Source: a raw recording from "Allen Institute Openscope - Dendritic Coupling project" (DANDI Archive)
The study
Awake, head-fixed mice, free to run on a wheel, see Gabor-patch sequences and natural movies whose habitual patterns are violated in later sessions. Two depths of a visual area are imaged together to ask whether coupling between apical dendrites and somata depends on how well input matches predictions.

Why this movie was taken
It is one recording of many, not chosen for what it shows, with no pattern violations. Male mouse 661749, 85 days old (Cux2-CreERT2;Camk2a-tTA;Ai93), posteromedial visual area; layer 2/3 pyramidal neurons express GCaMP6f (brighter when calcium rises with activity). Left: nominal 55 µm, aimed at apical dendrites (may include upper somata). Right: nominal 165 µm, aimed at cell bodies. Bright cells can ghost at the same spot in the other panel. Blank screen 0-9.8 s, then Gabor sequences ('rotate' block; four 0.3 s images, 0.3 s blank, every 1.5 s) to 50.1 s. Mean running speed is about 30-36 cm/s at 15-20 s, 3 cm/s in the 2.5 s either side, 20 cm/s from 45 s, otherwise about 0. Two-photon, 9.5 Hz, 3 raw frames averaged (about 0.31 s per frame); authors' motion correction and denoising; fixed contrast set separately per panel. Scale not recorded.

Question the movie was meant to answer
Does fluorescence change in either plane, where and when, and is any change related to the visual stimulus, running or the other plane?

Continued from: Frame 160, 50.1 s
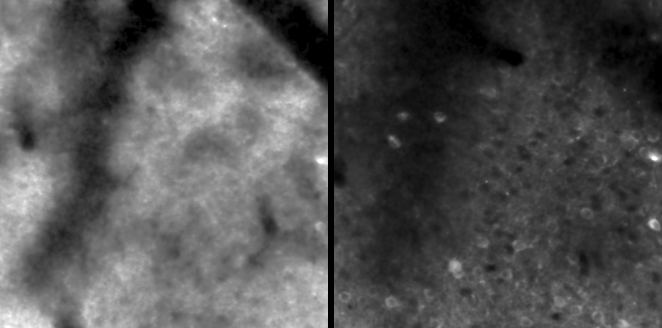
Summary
Layer 2/3 pyramidal neurons receive input on apical and basal dendrites and fire when their somata integrate enough of it; GCaMP6f reports the calcium that follows. Throughout this movie activity is sparse: single somata brighten for about one to several seconds while most neighbours stay dim. The same few cells recur. On the blank screen a filled neuron bursts from 0.6 s and again near 3.8 s, joined at about 1.3 s by an edge soma and a vessel-shaded soma. Gabor onset at 9.8 s recruits no visible population. A second shaded soma is active near 14 s, and the first again from about 16 s, peaking at 17.0 and 20.2 s, mostly during fast running. As running ends a corner soma and two others fire together at 21.1 to 21.4 s. With the mouse still, isolated cells fire at 25.2 s and, again the first shaded soma, at 36.2 s; the filled neuron and edge soma fire together from 37.8 s, and the corner soma from 42.9 s. During the last run four somata rise at 46.0 to 46.6 s, the edge soma bursts at 47.6 and 48.9 s, and shaded somata rise by 50.1 s. The neuropil of both planes varies by several percent, highest at about 38 to 42 s.

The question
Partly answered. Deeper-plane fluorescence clearly changes in individual somata (1.3, 14.2, 21.4, 38.1, 44.1, 50.1 s). No change is reliably tied to Gabor images: some 25 soma onsets fall evenly through the 1.5 s cycle and cells fire before stimulation, although single spikes are often missed in this line [PMC8060029]. Any neuropil ripple at the sequence rate is below about 0.5%. Running is not consistently linked: the first run brings one active soma, the second about ten onsets in five seconds, against nine in the preceding 22.5 s. The shaded soma of the first run also fires at rest with and without stimuli. Most bright shallow changes copy a deep soma's position and timing, including the nuclear ring at 22.1 s and the compact blob at 42.2 s, so they are probably ghosts. Two shallow signals are not simple copies: a diffuse rise and fall shared with the deeper neuropil, and brief small spots. Coupling of a soma to its own dendrites is neither shown nor excluded. The denoising spreads events about three seconds either way, so slow onsets and tails should not be read as firing.

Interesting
1. The filled neuron lacks a dark nucleus even when unsaturated, and its plateau lasts about 30 s between bursts. It probably carries nuclear or excess indicator, which in other work broadens and slows transients [PMC9699699] (fairly sure). Nuclear staining, or targeted recording of spikes with calcium, would test this.

2. Somata fire in small clusters: at 0.9–1.3, 21.1–21.4, 37.8–38.1 and 46.0–46.6 s. Onsets within 0.35 s of each other are about twice as common as random timing predicts. The clusters at 21 and 38 s come with a diffuse rise of several percent in both planes. A shared input or arousal change could drive both, but few events and crosstalk or out-of-focus light limit this (low confidence). Longer recordings with pupil size, and a calcium-insensitive marker, would test it.

3. Small shallow spots flash at 20.5, 21.1, 37.5, 38.1 and 43.2 s without any change below them. They could be local calcium events in dendrites or axons of labelled cells, although their parent cells are unknown (low to moderate confidence). Fast volumetric imaging, tracing each branch to its soma, would separate these.

